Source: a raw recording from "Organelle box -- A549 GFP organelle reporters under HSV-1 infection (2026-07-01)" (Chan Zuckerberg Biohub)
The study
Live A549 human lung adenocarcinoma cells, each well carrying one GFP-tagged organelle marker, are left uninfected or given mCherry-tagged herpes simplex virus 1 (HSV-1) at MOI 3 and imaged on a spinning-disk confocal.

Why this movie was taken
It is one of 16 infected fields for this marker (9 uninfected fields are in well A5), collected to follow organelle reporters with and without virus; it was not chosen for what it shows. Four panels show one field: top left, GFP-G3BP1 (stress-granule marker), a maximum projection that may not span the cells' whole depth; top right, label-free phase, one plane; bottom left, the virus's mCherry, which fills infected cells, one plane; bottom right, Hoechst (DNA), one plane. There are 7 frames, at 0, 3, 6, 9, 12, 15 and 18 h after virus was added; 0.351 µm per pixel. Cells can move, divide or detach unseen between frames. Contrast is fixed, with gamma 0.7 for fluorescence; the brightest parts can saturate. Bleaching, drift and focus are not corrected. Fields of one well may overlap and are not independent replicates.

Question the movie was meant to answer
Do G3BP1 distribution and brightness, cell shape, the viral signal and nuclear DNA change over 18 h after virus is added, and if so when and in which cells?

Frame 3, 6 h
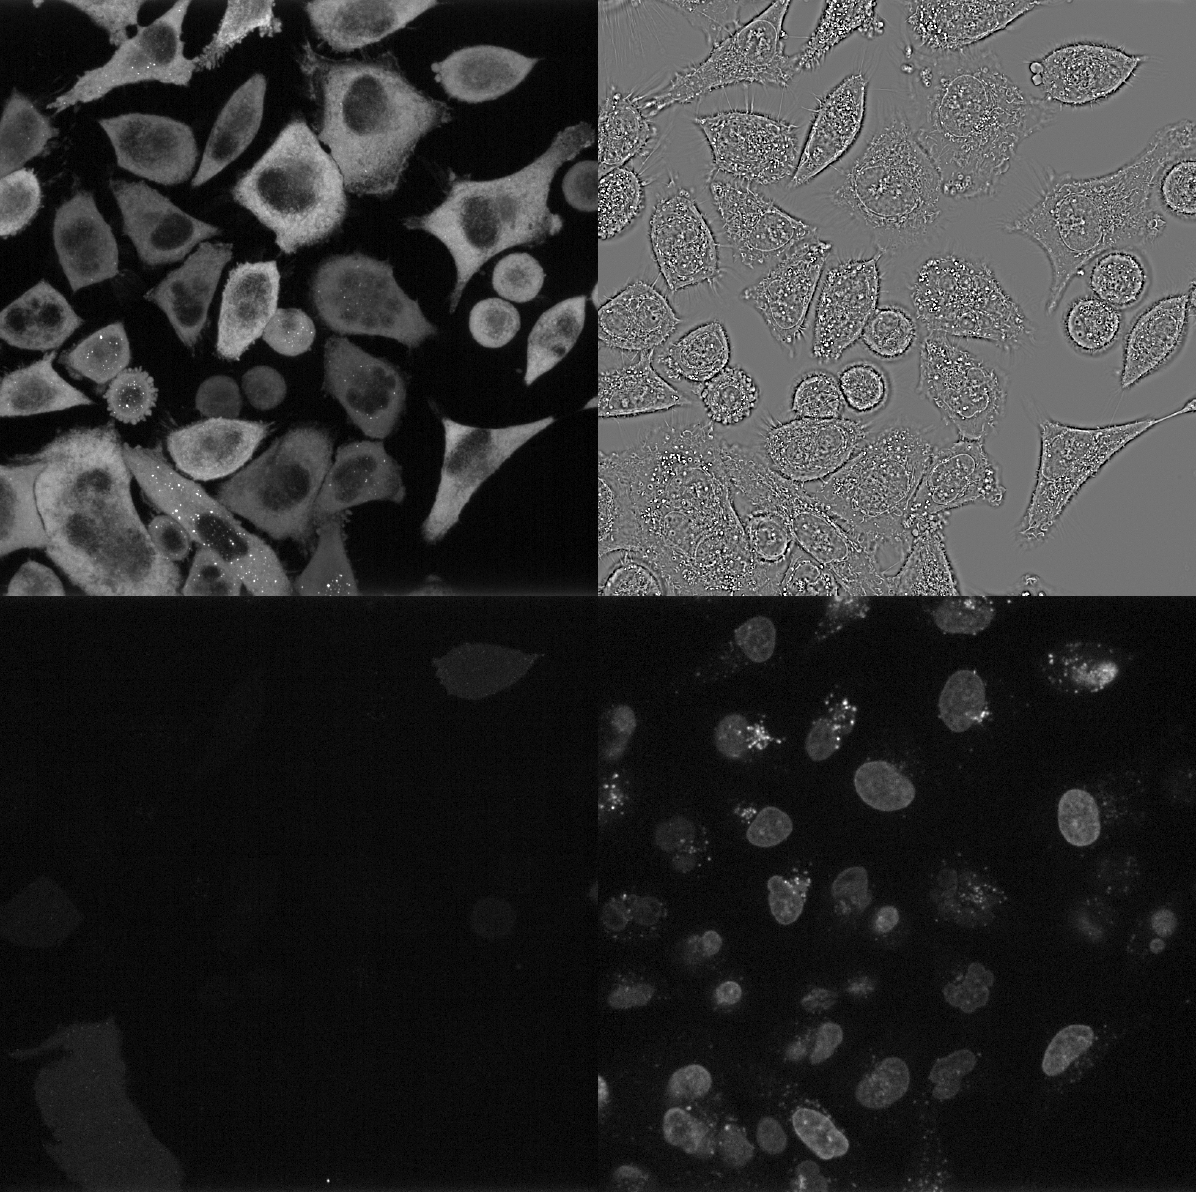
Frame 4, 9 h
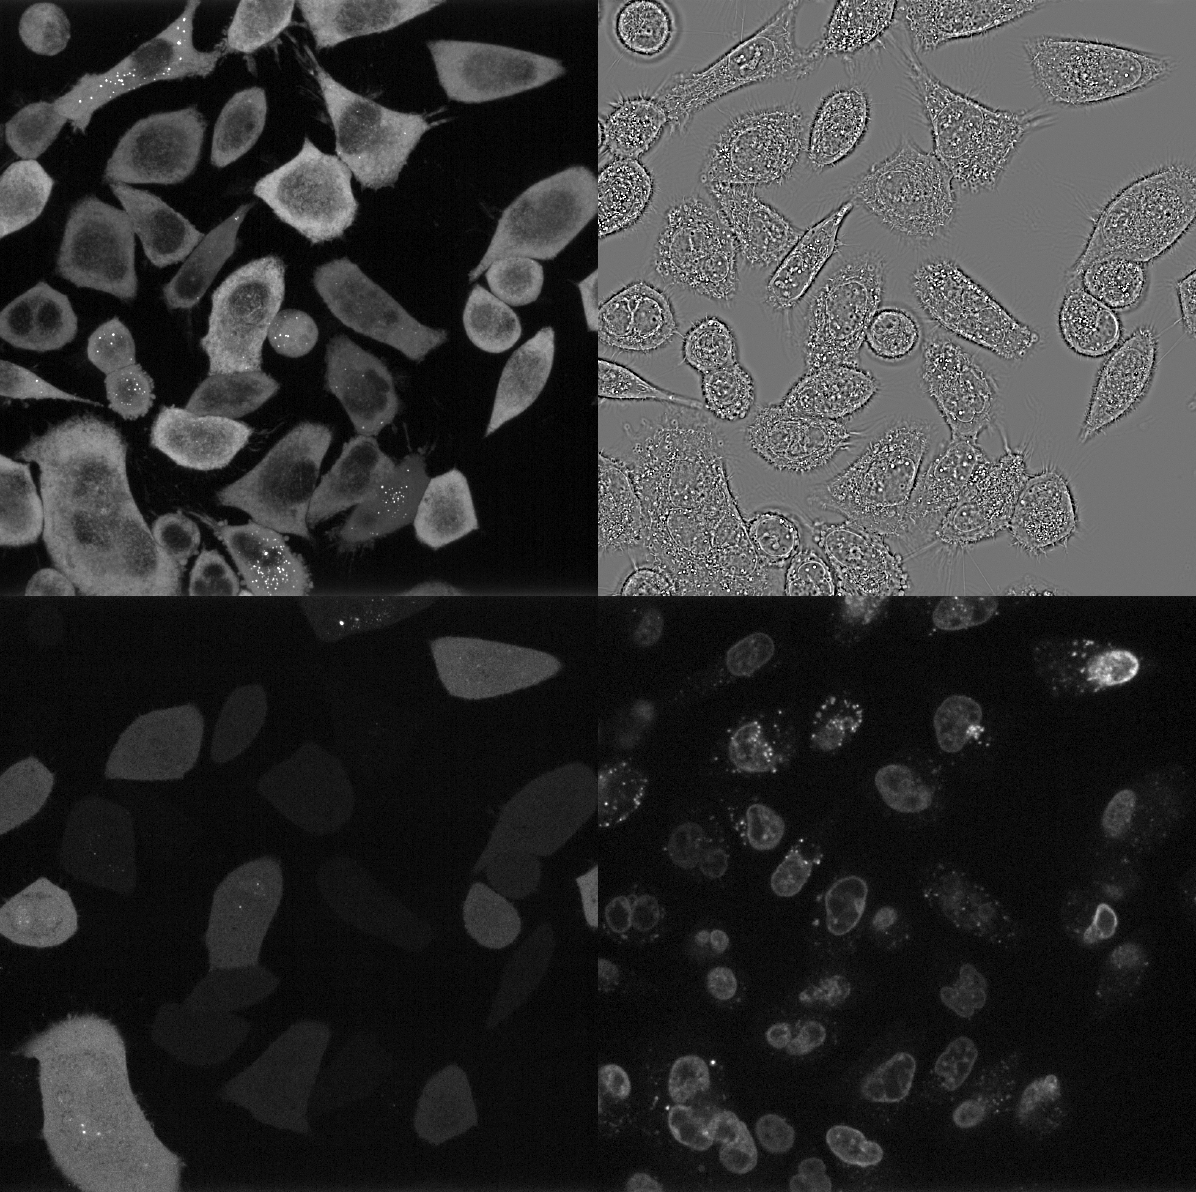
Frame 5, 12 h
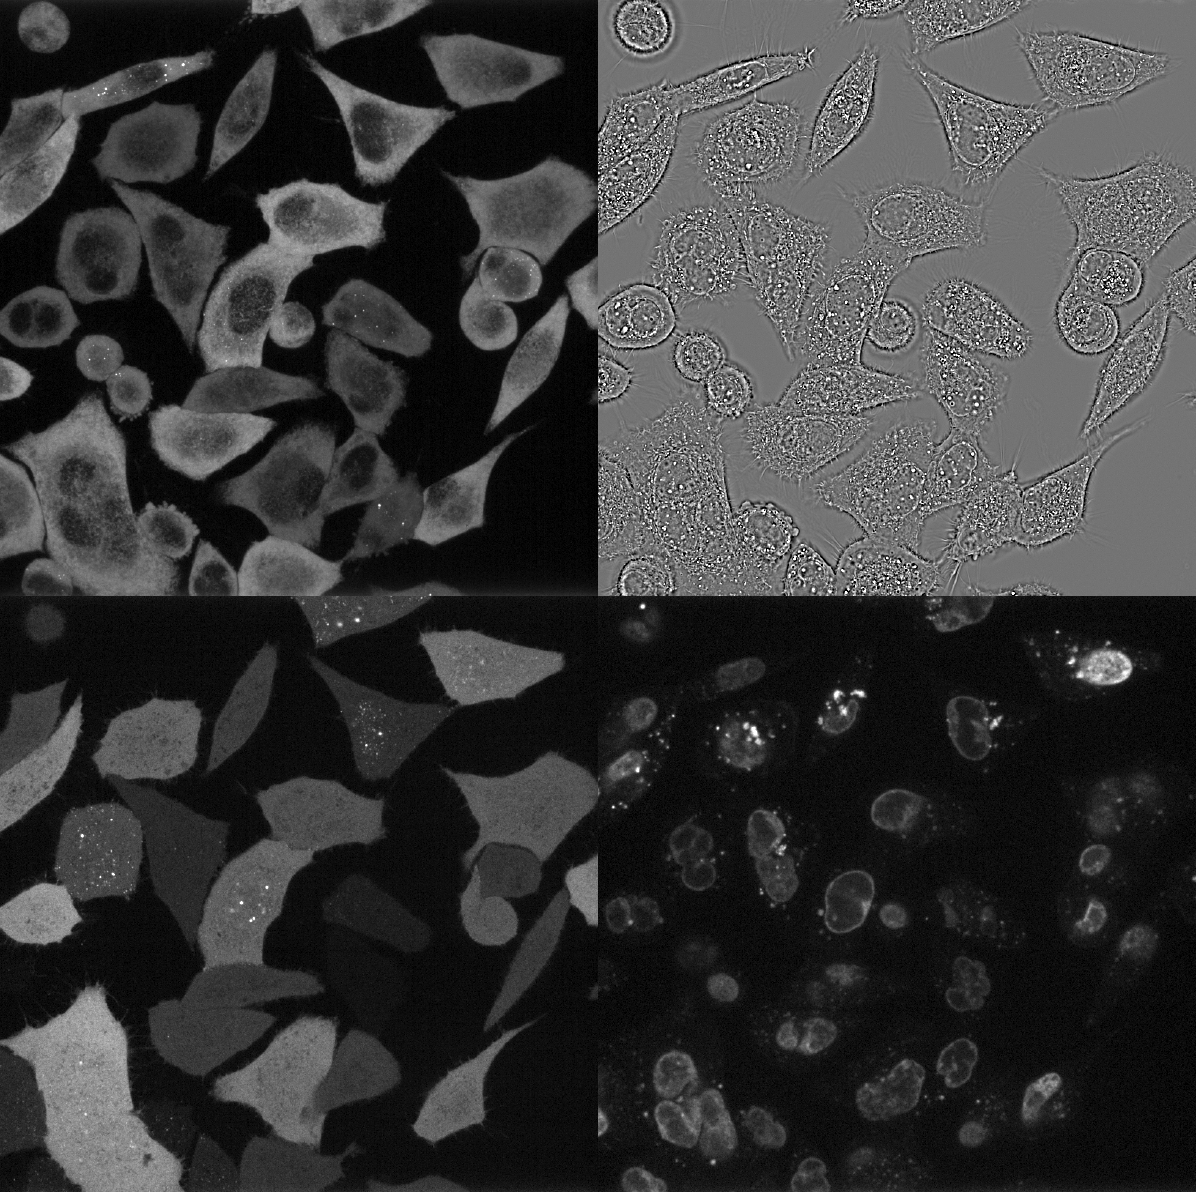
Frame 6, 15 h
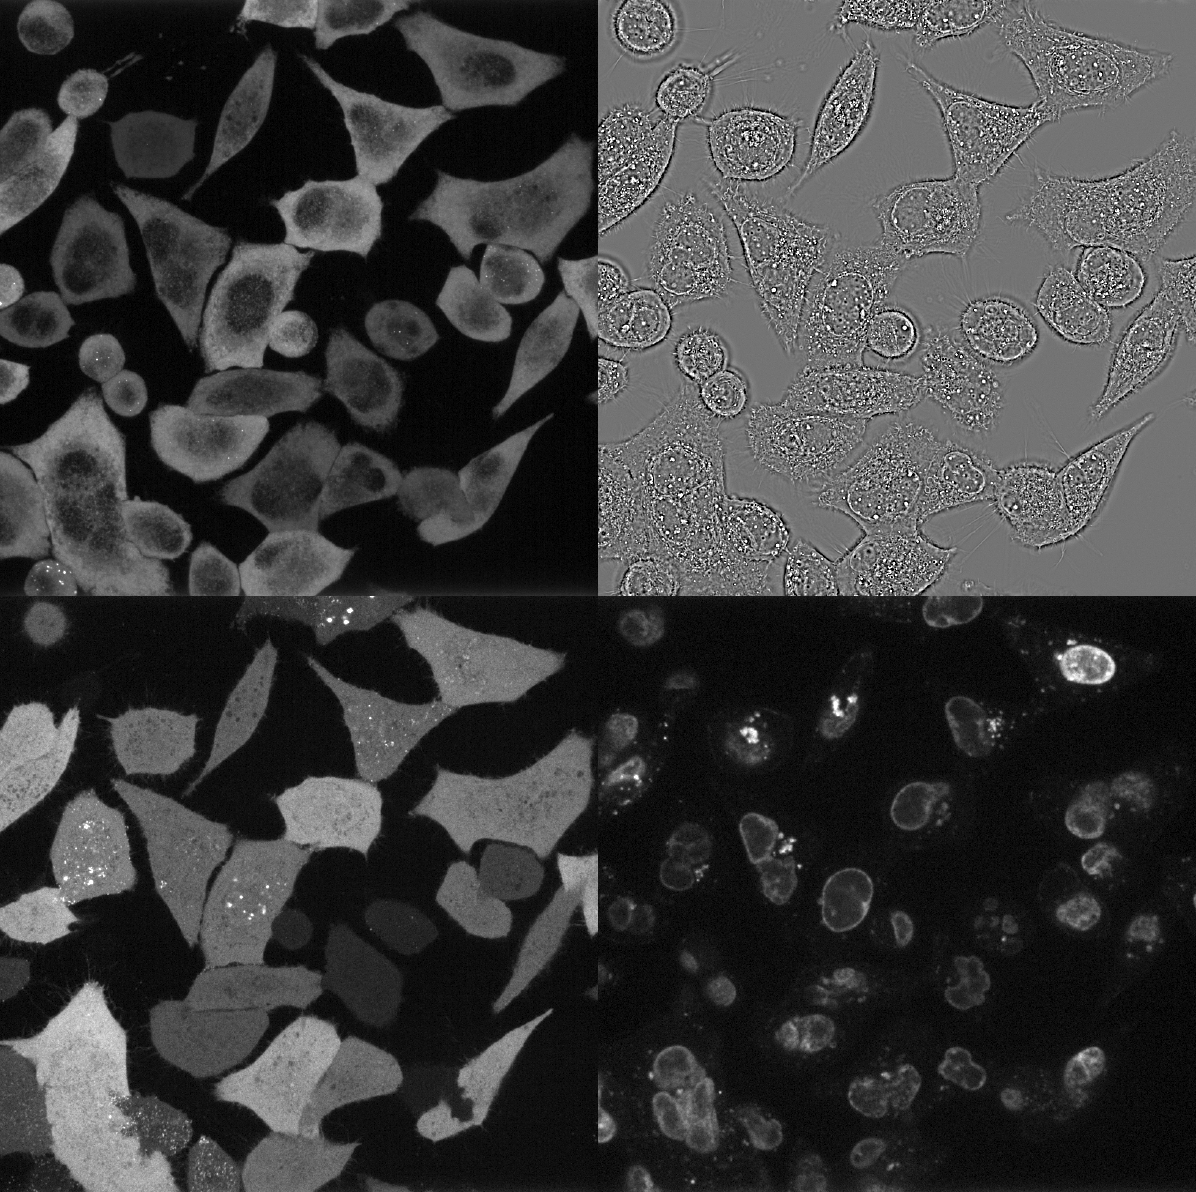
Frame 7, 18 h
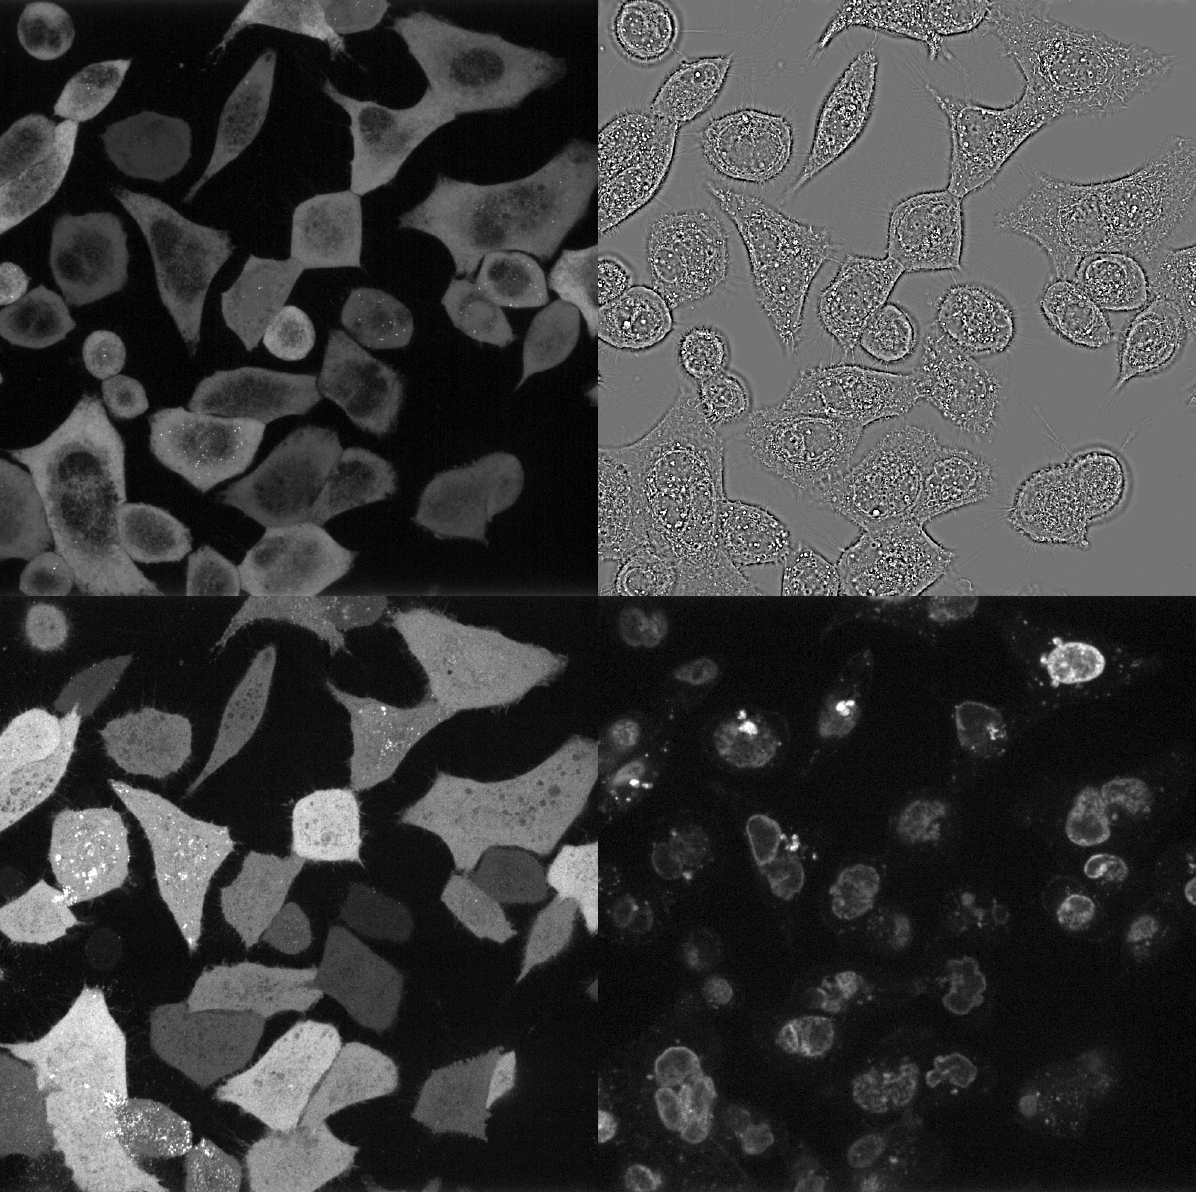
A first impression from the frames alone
Stress-granule-like G3BP1 puncta form first in reporter-dark cells, then wane, and the cells become mCherry-positive only later. Seen: at 6-9 h the most granulated cells lack clear mCherry while the expressers keep G3BP1 dispersed. The upper-left cell goes from about 9 to 31 to 8 puncta, rounds up with almost none, then re-spreads carrying mCherry at 18 h. The granulated cell beside the multinucleate one appears to be replaced by a granule-free expresser at 12 h. Established: HSV-1 proteins counter PKR-eIF2alpha signalling. Inference: a granule episode may mark cells whose infection is delayed, either because translation arrest slows viral expression or because a low genome dose delays both expression and suppression. Puncta wane in some cells before mCherry is clear, so either immediate-early or tegument functions act before the reporter is detectable, or the stress response adapts by itself.

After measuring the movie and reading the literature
Stress-protein dots appear before the virus glow
In lung cells given herpes simplex virus, clusters of small dots of a stress-granule protein at 9 h were found only in cells not yet glowing with the virus's marker, mostly faded before the glow became clear, and went with a later glow, though this link to delay was found after the fact and its cause is untested.

The tests that would give cause cannot be run here: fine time sampling, cells lacking PKR or RNase L, and granule markers other than G3BP1. What follows is order and association in one infected well.

Cells under stress pack stalled messages and G3BP1 into granules. Reviews say two HSV-1 strains do not make them accumulate, whereas virus lacking vhs does. In this movie granule clusters are absent at 0 and 3 h, appear at 6 h, peak at 9 h and mostly fade. At 9 h all 11 granulated cells in four infected fields sit at or near background mCherry. Among cleanly segmented cells, 8 of 50 dark and 0 of 53 positive ones had at least four puncta (p=0.002). Two control fields gave no cluster in 14 frames. Bleed-through is excluded for mCherry and unlikely for Hoechst. Projection of GFP against a single mCherry plane could hide weak expression, but would not readily make clusters only in infected fields.

I followed six granulated cells by hand. Four became clearly positive, one marginally and one never. The upper-left cell rounds up and re-spreads with clear mCherry at 18 h; fibres along its old outline support a single cell. The cell beside the multinucleate one changes from 18 puncta to none with mCherry between 9 and 12 h; whether it is one cell is open. In two cells puncta fell from 20 to 2 and 4 to 0 while mCherry was still at background, so fading does not require visible expression.

Do granules go with delay? My first test said no, but merged segments had lent neighbours' signal to granulated cells. With small segments only, granulated dark cells have lower later mCherry than other dark cells: medians 0.4 and 2.4 at 12 h (p=0.04), 5.5 and 23.6 at 15 h (p=0.06), 16.6 and 44.2 at 18 h (p=0.08). Groups are 6-7 against 19-26 cells and the cut was chosen afterwards, so this is suggestive. Low viral dose or poor cell health could cause both features; the compact pair looks unhealthy.

Evidence against a strict rule: some bright expressers carry clusters at 12-18 h, and one positive clean segment had three puncta at 9 h.

The dots are 0.35-0.7 µm wide. RNase L bodies in A549 look similar, so "stress granule" is unproven.

The nearest known work is the review above; a parallel is the antiviral programme confined to abortively infected cells. What seems new is the timed granule episode before reporter expression in the same live cells. All fields are from one well, 3 h apart.

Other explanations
1) Granules themselves slow infection: about 15%. For: later reporter in granulated cells. Against: one granulated position reached +100 at 18 h (identity uncertain), and order alone cannot show cause.
2) Common cause: low genome dose or poor cell state gives both granules and late reporter, about 45% (within the best explanation). For: the pair is compact, one member blebbing, and the lower one dims (GFP 58 to 29) and never glows.
3) Uninfected bystanders under paracrine or medium stress: about 20%. For: some granulated cells stay dark. Against: 4 of 6 hand-followed cells turned positive, though later infection is possible.
4) RNase L bodies rather than stress granules: about 40% as identity (separate axis). For: A549, small round dots. Not tested.
5) Well or handling stress: about 5-10%. Controls are one other well.
6) Imaging artefact: <5%. mCherry is one plane while GFP is a projection, so weak reporter can be missed; projection can also place dots from overlapping cells on one cell or miss dots outside its depth. It cannot readily make infected-only clusters in well-spread dark cells.

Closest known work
Nearest: PMC4810271 (opened, passages), review: stress granules do not accumulate with HSV-1 strains F and KOS; vhs-defective HSV-1 gives late spontaneous granules; several viral proteins counter eIF2alpha phosphorylation. Same: granules are scarce in expressing cells. New here: a 6-12 h granule episode in reporter-dark single cells followed to later expression.
PMC6821131 (opened, passages): vhs-null virus triggers PKR and granules; mutant virus, no live order.
PMC7008361 (opened, passages): small G3BP1 RNase L bodies in A549 after dsRNA; no herpesvirus.
PMC6570482 (opened, passages): antiviral gene programme confined to a rare abortively infected HSV-1 subgroup; same logic, other readout, fibroblasts.
PMC10374626 (opened, passages): HSV-1 cell-state heterogeneity; my search terms returned no granule passage.
PMC11998503 (not opened, abstract opening): pseudorabies IE180 relocates G3BPs and blocks granules.

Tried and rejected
Corrected on review: my first draft said granules do not predict delay (p=0.13, 0.22, 0.31). That test included merged segments: the track at (368,494), +100 to +128, is a neighbour's signal, since the granulated cell there measured by hand is +0.8 at 12 h and +6.4 at 15 h; the other3 track at (375,152) covers 31504 px. Both results are reported; the cleaned test is post hoc and its <6000 px form is below 0.05 only at 12 h with the original 4-puncta cut.
First spot detectors counted texture and edges, hundreds in controls, and were dropped. Two runs gave no output. The pooled percentile p value repeats cells and is not used. Replacement of the cell beside the multinucleate one cannot be decided.

